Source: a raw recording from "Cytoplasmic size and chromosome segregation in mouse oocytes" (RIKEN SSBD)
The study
The authors artificially halve or double the cytoplasm of mouse oocytes, film controls alongside, and examine the acentrosomal spindle and the chromosomes during meiosis I.

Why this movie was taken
It is one of many recordings collected to compare oocytes of different cytoplasmic size. The file name points to Figure 1C, but whether this oocyte is halved, doubled or control was not recorded, nor was the stage at the first frame. Left panel: confocal fluorescence, maximum projection of 11 planes 4 µm apart; green (EGFP) is probably spindle microtubules and magenta (mCherry) probably chromosomes, both inferred because the archive names no markers. Right panel: transmitted light, middle plane only. 200 frames about 5.03 min apart, 0 to 1000 min; 0.119 µm per pixel, 53 µm field, so parts of the cell may lie outside it. Jumps of the whole field are probably the microscope re-centring on the chromosomes. Images are smoothed (gamma 0.8), with one fixed contrast per channel for this movie; a weak channel can show mostly background, and bleaching is uncorrected. 24 frames are missing and black. The recording was not selected for what it shows and may be uneventful.

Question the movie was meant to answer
How do the spindle and chromosomes behave over time in meiosis I, and does this depend on cytoplasmic size?

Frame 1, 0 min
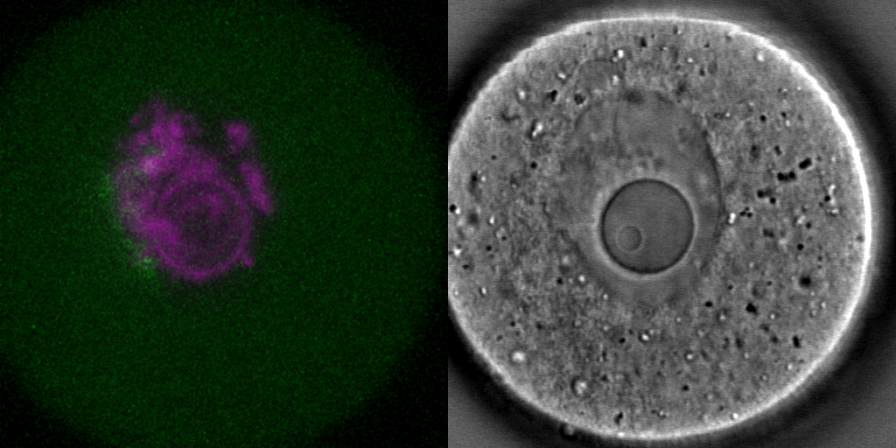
This is a mouse oocyte at the end of its long prophase I arrest, probably just entering meiosis I. A large nucleus, the germinal vesicle, still stands out as a smooth region in the granular cytoplasm, but it is irregular and its border is crisp on one side and blurred on the other, so its envelope may be starting to break down. The nucleolus persists as a compact sphere about 11 µm wide with a small vacuole. The probable chromosome marker rims it, as in the surrounded-nucleolus chromatin of fully grown oocytes, and also labels clumps nearby that are probably condensing bivalents.

Mouse oocytes lack centrosomes. In other work, Cdk1 activation dissolves the envelope, and acentriolar microtubule-organizing centres and chromatin-driven nucleation build a spindle, which aligns bivalents over hours, moves to the cortex and expels a polar body. Here the probable microtubule signal is mostly diffuse, with faint patches beside the nucleus that may be early organizing centres; no spindle exists yet.

The study asks whether cytoplasmic volume changes spindle assembly and segregation fidelity. This cell is about 50 µm across in the middle plane but about 56 µm at its widest in the projection, against 70–80 µm for an intact mouse oocyte (PMC4728387) and about 70 µm for two other oocytes of this dataset measured the same way. Its volume is therefore roughly half of theirs, so it was probably halved, though that is unrecorded.

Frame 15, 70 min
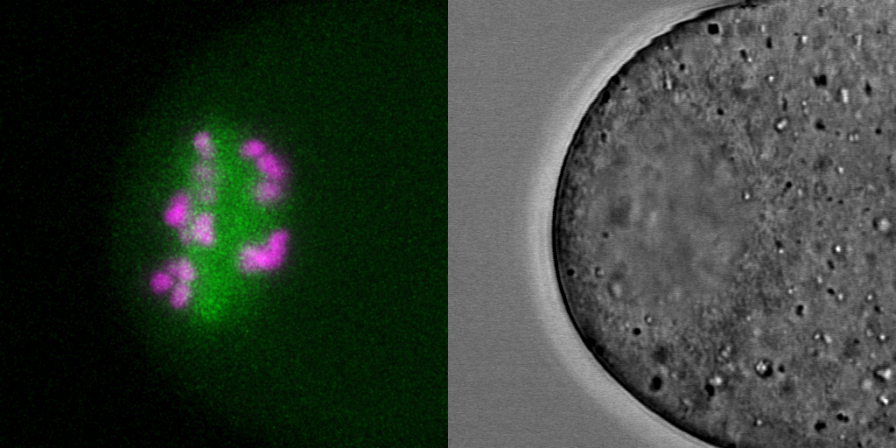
The oocyte has broken down its germinal vesicle and is now in prometaphase I, building a spindle without centrosomes. The nucleolus, already smaller at 10 min, has left only a faint trace at 20 min, when the nuclear border has dissolved, and is gone by 25 min with the chromosomes bright and compact. Probable microtubules then thicken around them, consistent with Cdk1-driven breakdown and chromatin-stimulated nucleation.

From 45 to 70 min the microtubule mass elongates to about 24 µm, while the chromosomes leave their central cluster and line its flanks. In other mouse oocytes, chromosomes are pushed to the surface of such a mass and form a prometaphase belt before aligning; this looks similar, but a projection cannot confirm a ring. There is no metaphase plate yet.

The assembly sits in a granule-poor zone about 12 µm off the cell centre. The chromosomes were already about 8 µm off centre inside the germinal vesicle at 10 min and 11 µm at 20–25 min, so the spindle is forming close to where an eccentric nucleus broke down, and this position need not mean spindle migration; rotation of the oocyte may add to the apparent offset. The cell outline is drawn in around this region from 20 min and is filling out again by 70 min.

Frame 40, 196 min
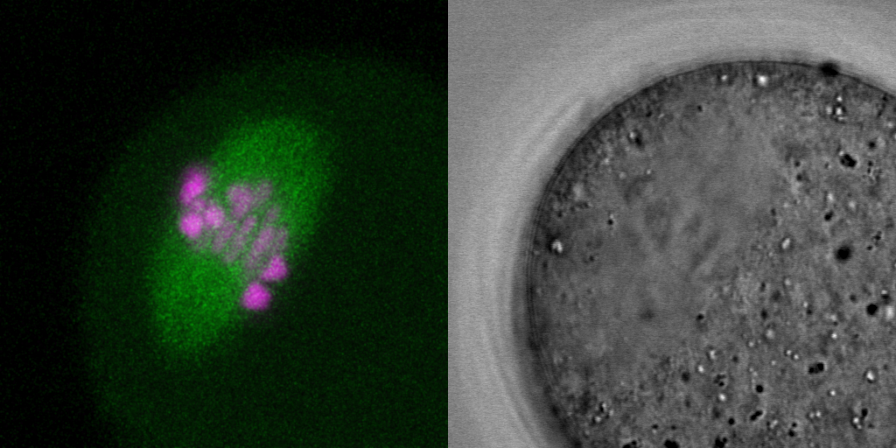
The oocyte turns its microtubule mass into a bipolar spindle, then gathers its bivalents at the middle. The spindle lengthens from about 24 to 32–33 µm by 95 min and stays near that length until about 176 min, so elongation precedes most of the alignment. At 111 min chromosomes still spread along nearly its whole length, and one sits at a pole until about 151 min. By 156 min none remains there, and by 196 min nearly all form a loose band across the equator.

The bivalents, also faintly visible in transmitted light, are now drawn out along the spindle axis. This suggests opposing pulls on homologous kinetochores, with chiasmata resisting, although attachments cannot be seen. In other mouse oocytes kinesins aid congression and stable end-on attachments mature later, so this is probably late prometaphase.

The spindle stays off centre and lies almost parallel to the nearest cortex, with both poles about 6–10 µm from it, so it shows no pole-first migration. The cell outline fits a diameter of about 55–58 µm, again consistent with a halved oocyte.

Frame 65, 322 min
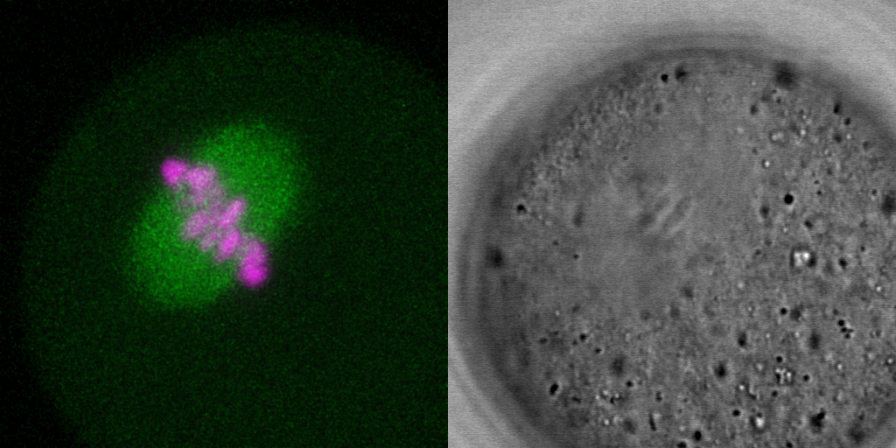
The oocyte is holding its bivalents at the equator of a spindle that is becoming shorter, and it has not entered anaphase. The spindle shrinks gradually from about 32 to 27 µm by 281 min and then holds that length. Its microtubules may be reorganizing as bivalents biorient, but tilt out of the projection plane could also shorten it.

Alignment keeps fluctuating rather than tightening steadily. The bivalents form a compact band at 261 min, loosen again by 302 min, when at least one lies off the band, and regroup by 322 min. Their axial stretching, clear in transmitted light at 261 and 322 min, still suggests tension across homologues. The outermost bivalents sit at or beyond the edge of the dense microtubule signal, where their attachments may be less secure.

This is probably prometaphase grading into metaphase I; in other oocytes, APC/C activation ends this phase hours later. I see no clear migration to the cortex.

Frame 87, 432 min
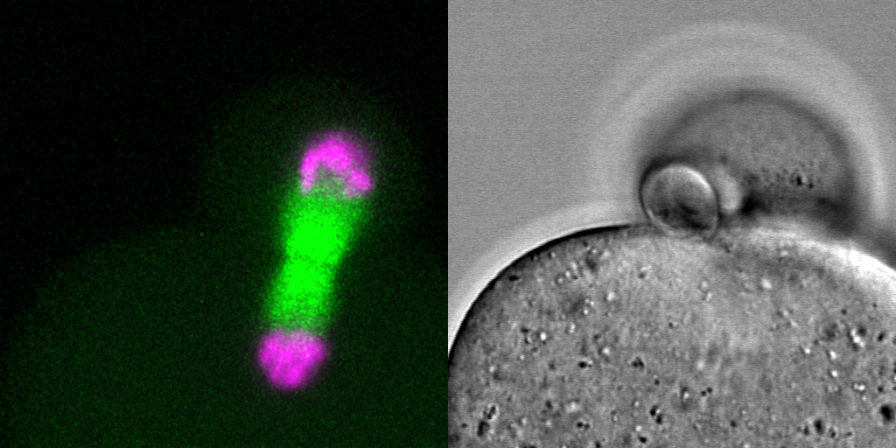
The oocyte enters anaphase I between 412 and 417 min, separates its homologous chromosomes and pushes out the first polar body. APC/C has probably degraded securin and cyclin B, letting separase cut arm cohesin. Until 412 min the bivalents remained a loose band, with some off the equator. From about 342 min the spindle, which had lain parallel to the cortex, pivoted by roughly 40–50°, bringing one pole from about 12 to 6 µm from the cortex while the other moved inward. It also shortened from about 24 to 21 µm, although tilt could contribute.

The chromosome sets are about 11 µm apart at 417 min, 22 µm at 422 min and 23–24 µm by 432 min. At 417 min one chromosome lags about 3 µm behind the set bound for the polar body; by 422 min it trails that set's inner edge, and none lags by 432 min. The two sets carry similar chromosome signal, but an error of one chromosome would not show.

The cortex bulges as two lobes at 422 min. One becomes the polar body, about 27 µm wide and so large, as expected but not proof of halving; the other probably shrinks to the small sphere, about 9 µm wide, at the cleft. Microtubules condense into a bright midzone with a thin dark line at its centre from 427 min, as in a forming midbody. It spans the cleft, so cytokinesis is advanced but abscission is not shown.

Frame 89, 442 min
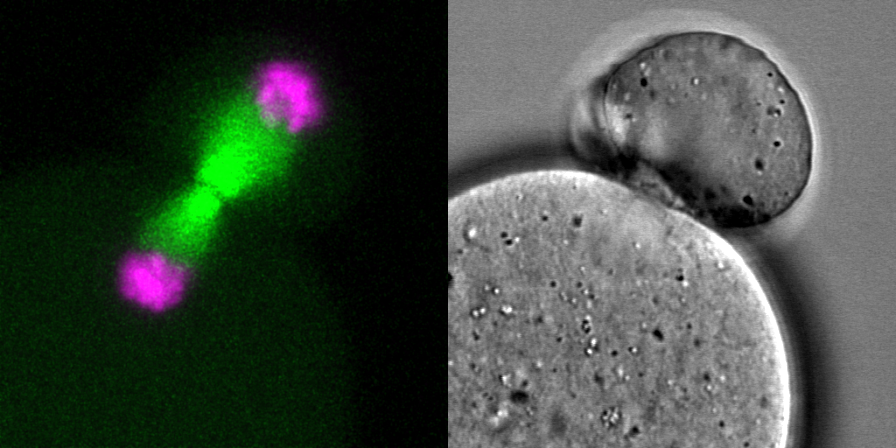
The oocyte is in late cytokinesis, with the contractile ring probably squeezing the spindle midzone into a midbody. In ten minutes the bundle's waist narrows from about 6 to 4 µm and its sides flare into an hourglass. The dark line across the waist is sharper, as expected where crosslinkers pack overlapping antiparallel microtubules and keep the tagged protein out. Microtubules still span the cleft, so abscission is not shown.

The chromosome sets move from about 24 to 27 µm apart, consistent with continued anaphase B elongation, although reduced tilt could contribute. Microtubules thin out near both sets, especially on the oocyte side, probably as spindle fibres disassemble while the midzone persists. The polar body's set resembles an open ring and the oocyte's a solid cluster, perhaps only because of viewing angle. No chromatin bridge or laggard is visible.

The oocyte's arc now fits a diameter near 55 µm beside a 24 µm polar body, strengthening but not proving my suspicion of halving.

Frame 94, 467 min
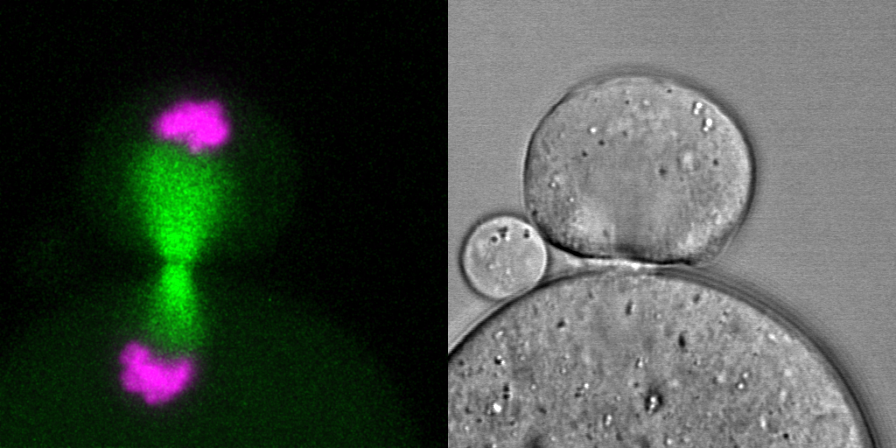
The oocyte is still in late cytokinesis and slowly drawing the polar body away, with the midzone bundle keeping the two cells connected. The chromosome sets move from about 27 to 30 µm apart. Part of this precedes the reorientation seen by 462 min, so it fits slow residual anaphase B elongation or separation of the cell bodies, although changing tilt also contributes.

The waist stays near 3–4 µm with a dark central line, suggesting that the ring has largely stalled against the compacted bundle. Abscission has not occurred. Beside it, the microtubule signal dims and the polar-body half flares into a broad cone, while the oocyte half stays narrow, probably reflecting loosening of midzone bundles; bleaching may add to the dimming.

Both chromosome sets stay compact, with no bridge or sign of nuclear reformation, as expected between meiotic divisions. The polar body's set now looks like a crescent, so its earlier ring was probably a matter of viewing angle. The sphere at the cleft is about 10 µm wide, granular and without visible chromosomes, so it is probably a cytoplasmic bleb or fragment left from polar body formation.

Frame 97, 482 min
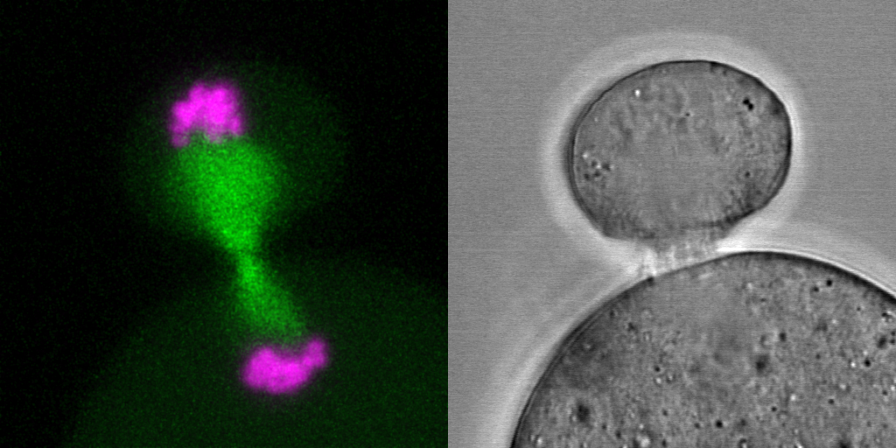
The oocyte and polar body remain joined in late cytokinesis, while the old midzone keeps loosening and losing microtubules. Its brightness falls on both sides of the cleft, and the polar-body half swells into a diffuse mass about 12 µm wide, consistent with bundles splaying and depolymerizing, though bleaching may add to the loss. The waist is now about 3 µm, so abscission is still not shown. Its dark central line has become faint, perhaps from tilt rather than midbody loss.

The chromosome sets lie about 32 µm apart, against 30 µm earlier. The pair has rolled, so I would not credit this small gain to spindle elongation. The polar body's set resolves into lobes reaching toward the midzone, probably individual dyads. Neither set decondenses, and no meiosis II spindle has formed.

In the middle plane, a streaked neck spans the cleft, perhaps membrane strands around the bridge. The granular sphere has left this plane, so it may be a loose fragment, but its fate is unknown.

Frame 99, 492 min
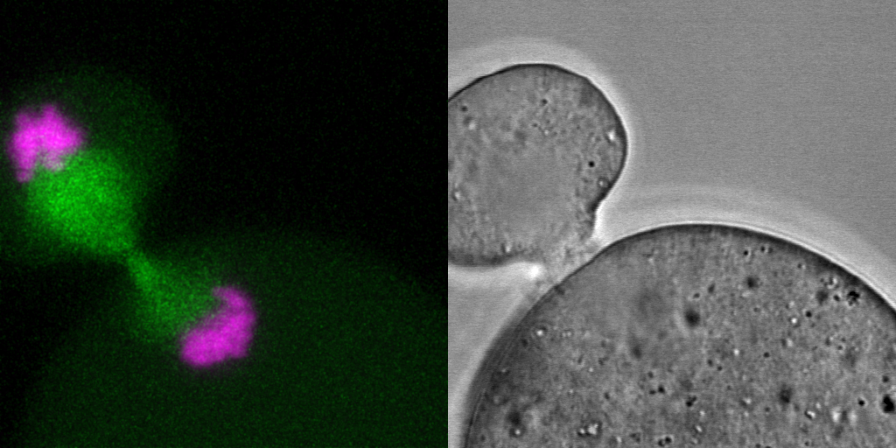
The oocyte and polar body are still joined, and the oocyte half of the midzone is now loosening as the polar-body half did earlier. Microtubules that formed a narrow stalk at 482 min fan out by 487 min and reach the oocyte chromosomes as a faint cone about 9 µm wide at 492 min. Midzone crosslinks are probably releasing, though these microtubules could also contribute to a meiosis II spindle; I see no bipolar array yet. In the polar body, the microtubules fill a dim mass about 13 µm wide, which matches a granule-poor area in transmitted light and so probably still excludes organelles.

A waist of roughly 3 µm remains continuous, so abscission is not shown. The chromosome sets are 30–32 µm apart, with no further gain, suggesting that anaphase elongation has ended. The pair's axis swings by about 25°, mostly after 487 min, so some shape changes may reflect viewing angle. Both sets stay condensed, with the oocyte's now curved around the cone's broad end.

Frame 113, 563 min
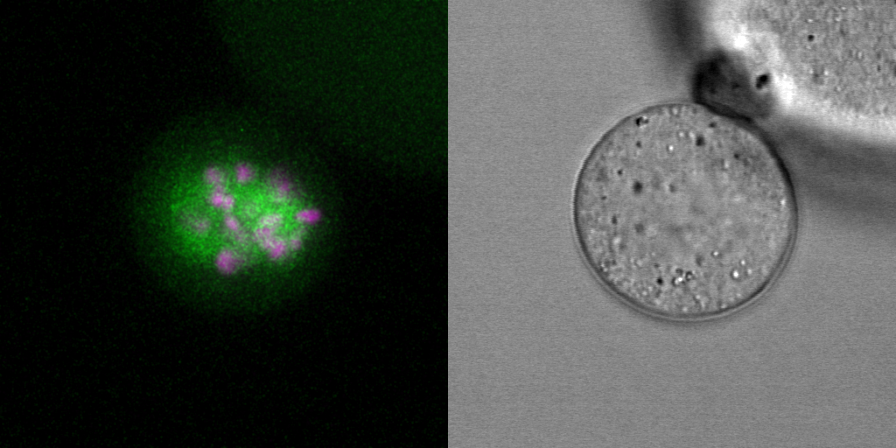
The oocyte and its polar body have both entered a meiosis II-like prometaphase, each building a spindle without decondensing its chromosomes. The midzone fades to two faint tapers meeting at the cleft at 503 min, and no microtubule bridge is visible by 508 min. Abscission is probable, but a thin membrane link could persist. Cdk1 is probably rising again, with chromatin promoting microtubule nucleation.

By 518 min the oocyte's chromosomes, probably dyads, surround a compact microtubule ball. By 528–538 min it has become a roughly 22–23 µm spindle with dyads along its flanks, echoing meiosis I but faster and shorter.

The polar body's chromosomes lie on the far side of the old midzone at 497 min, but by 508–513 min they form a bar with microtubules on both sides, so either new microtubules have grown opposite the remnant or the cell has also rolled. They scatter by 528–538 min. The mass reaches about 19 µm in a 26 µm cell, still without a stable plate. Its large cytoplasm may support this assembly.

At 543 min the oocyte's spindle is still in view, with one chromosome at or just beyond a pole. It is cut by the field edge at 548 min and gone by 553 min, probably because tracking switched to the polar body, so the current spindle is the polar body's.

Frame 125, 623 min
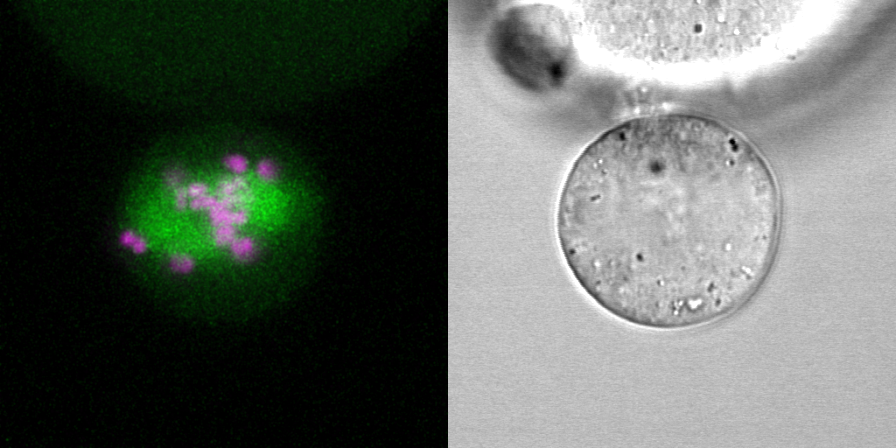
The polar body is turning its microtubule mass into a bipolar spindle and starting to gather its chromosomes, repeating in small the order of events in meiosis I. The mass lengthens from about 18 to 22 µm by 573 min, though tilt may contribute, and then mostly appears 20–24 µm long as its orientation changes. Since the cell is only about 26 µm wide, the poles now lie close to the cortex, which may limit further growth.

Chromosomes spread along the spindle until 593 min. By 613 min some cluster centrally, and by 623 min many form a loose oblique band between two microtubule-rich halves, probably through motor-driven congression. Alignment is incomplete: several dyads lie off the band, and a doublet sits at one pole, beyond the dense microtubules.

The spindle axis swings back and forth by about 40–90° between most frames, only minutes apart, while the contact with the oocyte shifts slowly. The granules in the middle plane reshuffle too, so the whole round polar body is probably rolling, although the spindle could also turn inside it. The granular sphere is probably the roughly 10 µm body beside the oocyte. The oocyte's own spindle remains outside the field.

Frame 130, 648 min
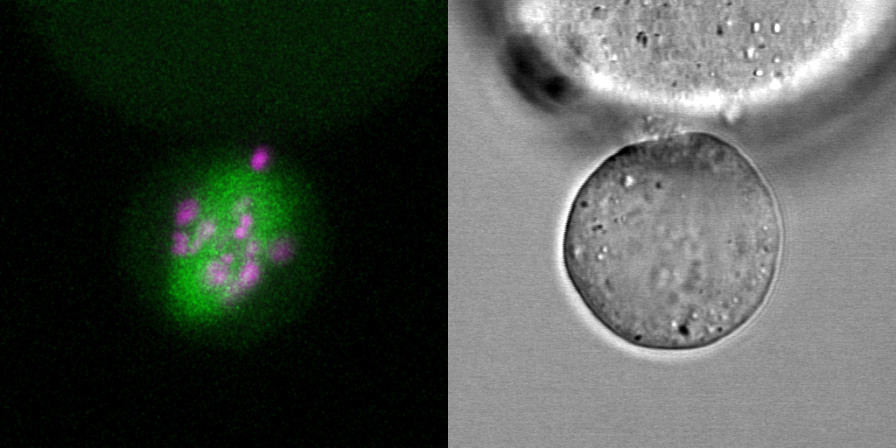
The polar body has not consolidated its metaphase plate; its spindle persists, with chromosomes still unaligned and no anaphase. The microtubule mass shortens from about 22 to 13 µm by 633 min, then appears about 20 µm long at 648 min on a new axis. So fast a reversal fits the spindle swinging nearly end-on and out again better than collapse and rebuilding. The oocyte and polar body keep much the same relative position, so the polar body may have rolled about their contact, or its spindle turned inside it.

Seen roughly end-on, chromosomes are scattered across the spindle's face and rim. In side view again, they form rows along the axis, and one lies beyond the dense microtubules at the pole facing the oocyte. The band I described at 623 min was therefore transient or partly due to viewing angle. Kinetochore attachments are probably still immature, and proximity to the cortex could hinder congression, though neither can be tested here.

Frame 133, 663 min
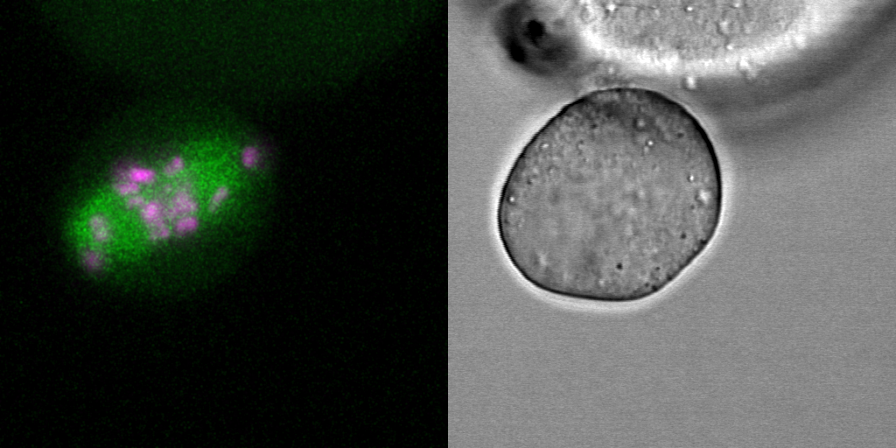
The polar body's spindle now lies almost flat in view, and most of its chromosomes again gather near the equator, so congression is probably continuing, though incompletely. The microtubule mass lengthens from about 20 to 23 µm by 653 min and then stays near that length, which fits reduced tilt better than rapid growth. At 653 min several chromosomes still form rows along the axis; by 663 min many make a loose, broad band between two microtubule-rich halves.

At least one chromosome remains near the pole facing the oocyte and two near the opposite pole, with another off the band. Such polar dyads probably lack stable attachments to both poles, and no anaphase has begun.

The spindle axis swings by about 30° between 653 and 663 min, more than the cell pair reorients. Both poles come within roughly 2 µm of the cortex, and the polar body becomes slightly less round, perhaps because the spindle presses on it, although rolling or contact with the oocyte could also contribute.

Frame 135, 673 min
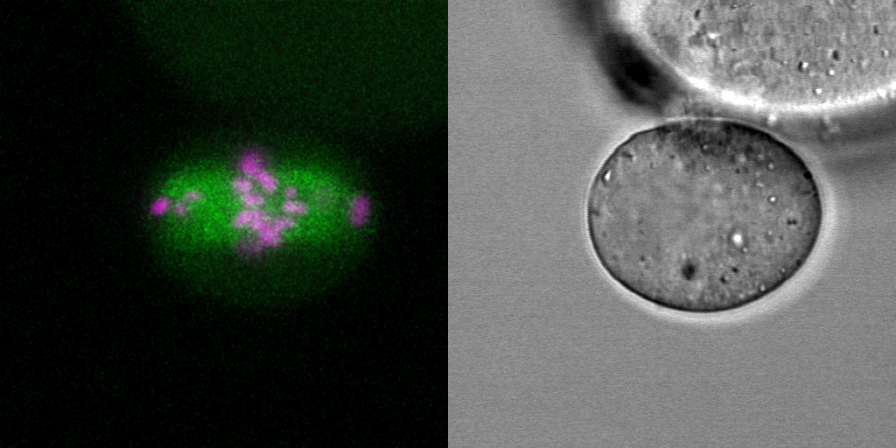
The polar body is tightening part of its chromosome set into a clearer plate, while a minority stay stranded at the poles. The loose, broad band of 663 min is now mostly an uneven column about 12 µm long across the equator, although a few chromosomes still sit to one side. Motor-driven congression and gradual biorientation probably explain this, but the turning spindle may also present the plate more nearly edge-on.

One chromosome lies just beyond the microtubules at each pole, about 24 µm apart, and two smaller bodies lie just inside one pole. They probably lack bipolar attachment and may be squeezed between spindle and cortex. With most chromosomes still at the equator, this is not anaphase.

The spindle keeps its length of about 23 µm but turns by roughly 25–30°, more than the contact with the oocyte shifts. The cell is now oval, about 28 by 23 µm, with its long axis along the spindle. This strengthens the idea that the spindle stretches this small cell, though rolling could contribute.

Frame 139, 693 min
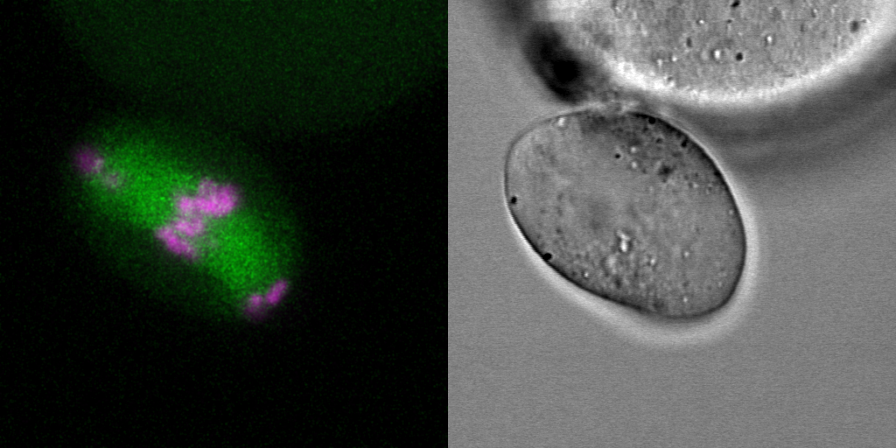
The polar body has gathered its central chromosomes into a more compact metaphase-like plate, but those at the poles have not joined it, and no anaphase has begun. The central set still looks loose at 678 min; by 693 min it forms a band about 10 µm long, in two clumps, across the spindle. At least one chromosome remains at one pole, with a fainter body just inside it, and a pair sits at the other. A checkpoint signal from such unattached or poorly attached dyads could delay division, as could meiosis II-like arrest; neither is tested here.

The two polar groups move from about 24 to 27 µm apart while the cell lengthens along the spindle, from about 28 by 23 to 33 by 22 µm. Some of this could come from rolling into the image plane, since the axis turns by about 35°. Yet the shared elongation fits a spindle pushing on a soft cortex, or a cell whose own stretching aligns and lengthens its spindle.

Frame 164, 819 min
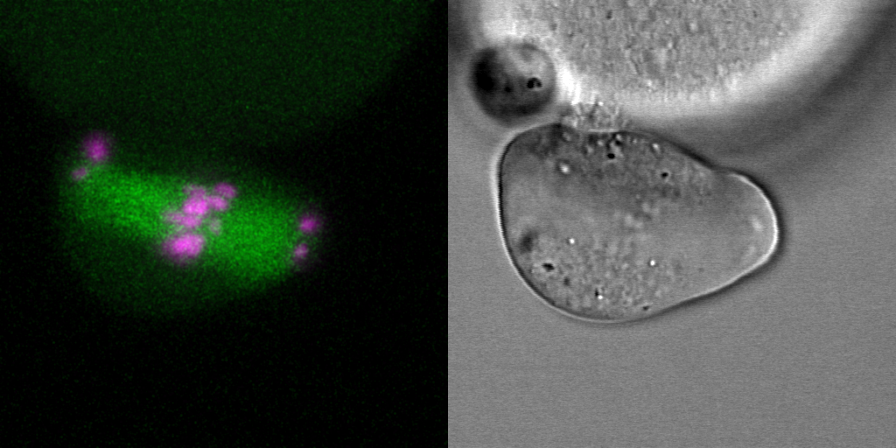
The polar body holds its spindle in a metaphase-like state for about two hours while its cortex bulges over the spindle poles. The central chromosomes form a column roughly 10 µm long that keeps changing rather than steadily tightening: it is narrow at 714, 759, 779 and 809 min and looser at 724–754, 794 and 819 min, either from fluctuating alignment or tilt. Small chromosomes stay at both poles, so the stranded dyads have still not congressed. With the polar groups about 26–29 µm apart and the plate undivided, anaphase has not begun. This persistence fits meiosis II-like arrest (Emi2 restraining APC/C in eggs) or checkpoint signalling.

The cortex protrudes at the pole away from the oocyte contact from about 729 min onward, changing form and ending as a broad, granule-poor lobe; the opposite pole bulges briefly by 779 min. Because the spindle barely lengthens after 714 min, pushing alone seems insufficient. In mouse eggs, chromosomes can induce a cortical actomyosin cap that protrudes (PMC3179692), so the polar chromosomes could be softening or driving the cortex locally. The bulges need not mean division: I see no cleavage between chromosome groups.

The wide swings of the spindle have stopped, probably because this elongated cell no longer rolls freely.

